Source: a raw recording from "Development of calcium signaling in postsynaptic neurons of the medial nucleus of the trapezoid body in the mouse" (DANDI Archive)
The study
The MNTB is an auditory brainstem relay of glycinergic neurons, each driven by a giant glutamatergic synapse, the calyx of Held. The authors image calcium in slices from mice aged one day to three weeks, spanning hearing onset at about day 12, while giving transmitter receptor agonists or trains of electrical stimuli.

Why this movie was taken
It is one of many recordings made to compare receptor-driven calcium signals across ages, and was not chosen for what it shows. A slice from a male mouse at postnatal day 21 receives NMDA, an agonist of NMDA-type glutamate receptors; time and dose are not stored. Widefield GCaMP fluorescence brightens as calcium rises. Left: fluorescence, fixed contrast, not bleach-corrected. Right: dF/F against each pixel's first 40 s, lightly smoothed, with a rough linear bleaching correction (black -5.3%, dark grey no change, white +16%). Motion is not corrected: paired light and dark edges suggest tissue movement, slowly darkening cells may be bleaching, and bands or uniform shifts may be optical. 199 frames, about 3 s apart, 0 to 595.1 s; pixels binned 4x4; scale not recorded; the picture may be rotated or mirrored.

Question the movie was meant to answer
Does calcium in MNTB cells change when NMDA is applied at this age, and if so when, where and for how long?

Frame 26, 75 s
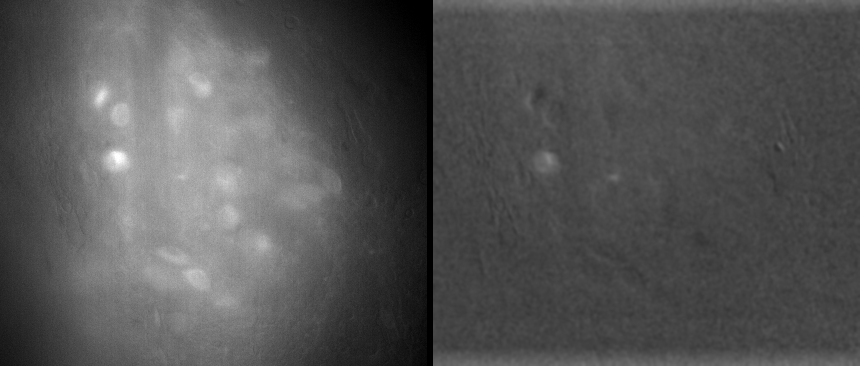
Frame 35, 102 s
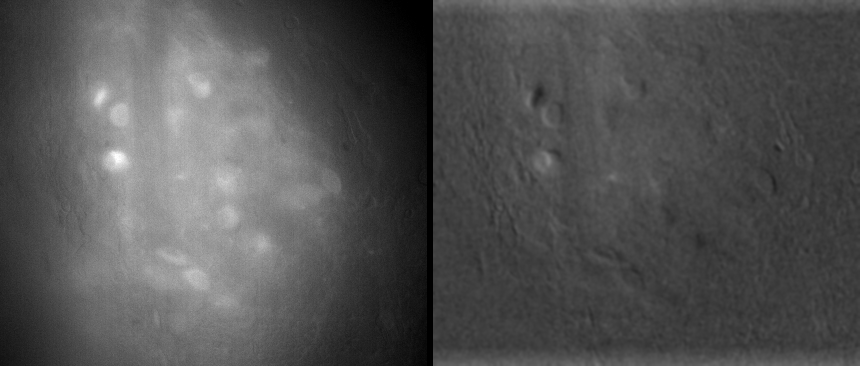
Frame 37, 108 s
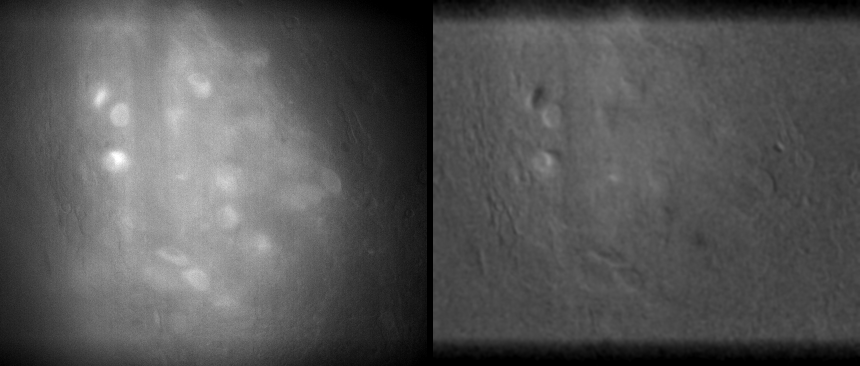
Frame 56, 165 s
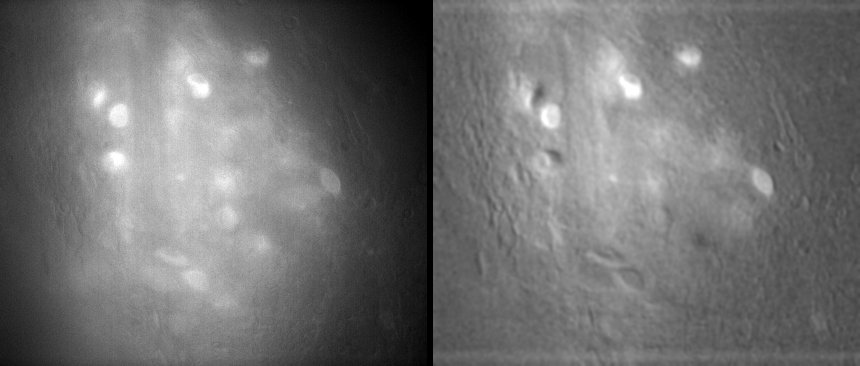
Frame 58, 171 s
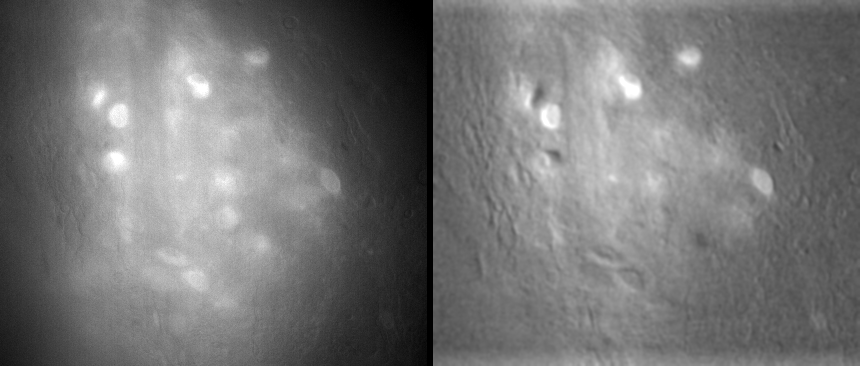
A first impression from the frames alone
Three scattered somata jump together within a few seconds in an otherwise staggered response. Seen: between about 132 and 138 s the upper central soma goes from near baseline to full height in about one frame, a diffuse patch beside it lights up, the far-edge soma rises sharply and the upper-border soma flashes. Cells lying between them stay near baseline. Established: MNTB neurons are driven by separate calyces and are not thought to excite each other strongly. Bath agonist diffusing in would not be expected to switch on distant cells together. Inference: a shared event may have triggered cells already primed by NMDA, such as a volley in afferent axons, a burst of firing, a potassium or glutamate release event, or electrical coupling.

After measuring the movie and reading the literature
Three separated auditory cells brighten within seconds
While a drug slowly switches on brainstem hearing cells one after another over about three minutes, three of the sixteen cells followed, well apart near one edge of the group, jump within the same six seconds; the jump is real and tighter than simple chance predicts, but it was seen once and its cause was not tested.

What cannot be said comes first. There is no blocker, stimulus log or second event, so the cause of this jump is untested. It happened once, in one slice, and was chosen by eye.

The P21 slice does respond to NMDA, weakly. With drift corrected, calcium rises cell by cell from the top of the picture to the bottom: half-rise frames run from 40 to 104 and follow vertical position (Spearman 0.76-0.81). The simplest reading is an agonist front, or a gradient of sensitivity (inference).

Within that sweep the reported jump is real in 3 of 16 units. From frame 45 to 46, ring-subtracted, the upper central, far-edge and upper-border somata gain 5.8, 2.8 and 1.5%; no other unit passes 0.44%. The border cell has begun one frame earlier, falls back, and makes its main rise later. No other band-free interval has more than one unit stepping over 1.5%. Raw-data handling is unlikely to have made it: every frame is kept, none is duplicated or banded there, drift is about 0.2 px or less and outside tissue shifts under half a percent. Binning and widefield blur do matter between the cells: the halo of the upper central soma explains much of the faint lift there, and it inflates z values. The patch moves with that soma and is not a separate unit. A common start in frame 45 is firm for the border cell, less so for the upper central, and not secure for the far cell.

Is a shared trigger needed? By half-rise times no: three cells within one frame occur in 53% of simulated sweeps. By step timing chance looks strained: with band frames removed p runs from 0.038 to below 0.001, though with them left in it reached 0.20. The far cell also jumps 29-38 s ahead of the fitted front. Against a trigger, 13 of 16 units do not clearly join, and upper central and far are uncorrelated outside the event (-0.02).

The premise that bath agonist cannot switch distant cells on together is too strong: in 2 of 3 P7-8 movies most cells reach half-rise within a 6-12 s IQR. None of 5 movies repeats the few-cell jump. The method would see it at 6 s, but movement and bands spoil both P21 companions.

The source paper averages 8-12 cells and, in the passages read, does not mention onset order. Possible substrates are in print: NMDA currents in immature calyces and non-calyceal inputs. What remains new is small: one coincident jump. I hold independent threshold crossing and a shared trigger at about 45% each. Fast imaging with tetrodotoxin and AMPA blockers would separate them.

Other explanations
(B) A shared trigger in cells primed by NMDA, about 45%: an afferent volley through branching axons, spontaneous glutamate release, or a potassium rise.
For: steps coincide; 3 of 16 units exceed 1.5% in one interval and no other interval has more than one; the border cell's brief flash decays before its own main response.
Against: one event only; 13 of 16 units do not take part clearly; the far cell's start at 44-45 is not secure; no second joint event, and increments outside it correlate at -0.02 (upper central/far), 0.08 (border/far) and 0.25 (upper central/border); the half-rise test is ordinary. The weak lift in cells between, which I first counted in favour, is mostly explained by halo light.

(2) Electrical coupling, or a glial or calcium wave, about 4%. Against: upper central-far and border-far are about 150-160 binned px apart (about 100 um if camera pixels are 6.5 um, inferred), and increments outside the event are nearly uncorrelated. My MNTB gap-junction search found no support, weak evidence.

(3) Spreading depolarisation, under 3%: most units do not move at frame 46.

(4) Optical or mechanical jolt, band, splice or drift, under 2%.

(5) Scattered light from one source, under 2% for the far cell: its step falls from 3.9% at the centre to 0.4% by about 27 px. Likely for much of the lift between cells.

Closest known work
Nearest: PMC13679670 (opened in passages): same data set; bath NMDA raises calcium in MNTB cells, weakest at P21 and AP5-sensitive. It averages cells and, in what I read, does not discuss onset timing. Left as new: only the ordered onset and one coincident jump in 3 of 16 units.
PMC9140167 (opened in passages): NMDA tightens synchrony of locus coeruleus neurons in newborn rat slices, where gap-junction coupling is discussed as the basis. Same: NMDA-promoted coincidence in a brainstem slice. Differs: nucleus, age, species, rhythmic activity, electrical recording.
PMC5541344 (opened in passages): NMDA causes inward current in calyx terminals of 7-9 day rats, so NMDA might excite afferents; younger, rat, no multi-cell imaging.
PMC13197447 (opened in passages): non-calyceal excitatory inputs to MNTB cells with asynchronous release, possibly from collaterals of calyx axons; electrically evoked, other species, not NMDA.
PMC9799098 (opened in passages): about 10% of mouse MNTB cells have multiple inputs; the passages read do not settle whether one axon drives several cells.
PMC4973988 (abstract opening only): recurrent inhibition to the MNTB in gerbil.

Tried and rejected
As causes: drift or focus jump, dark bands and global light shift, duplicated or spliced frames. As evidence: large z values in the event, after calibration on non-cell points showed inflation; the lift between cells, after its halo was measured; and the unringed shift test (all). Coincidence tests: half-rise ordinary, 20%-rise unusual; shift test mixed with band frames in, p 0.038 to below 0.001 with them removed. Increment correlations outside the event: no lasting coupling between upper central and far. Repeats: 0 of 5, with the method shown to find the main event at 6 s. Searches for MNTB gap junctions, spillover, branching axons and abrupt NMDA onset found no report of this.

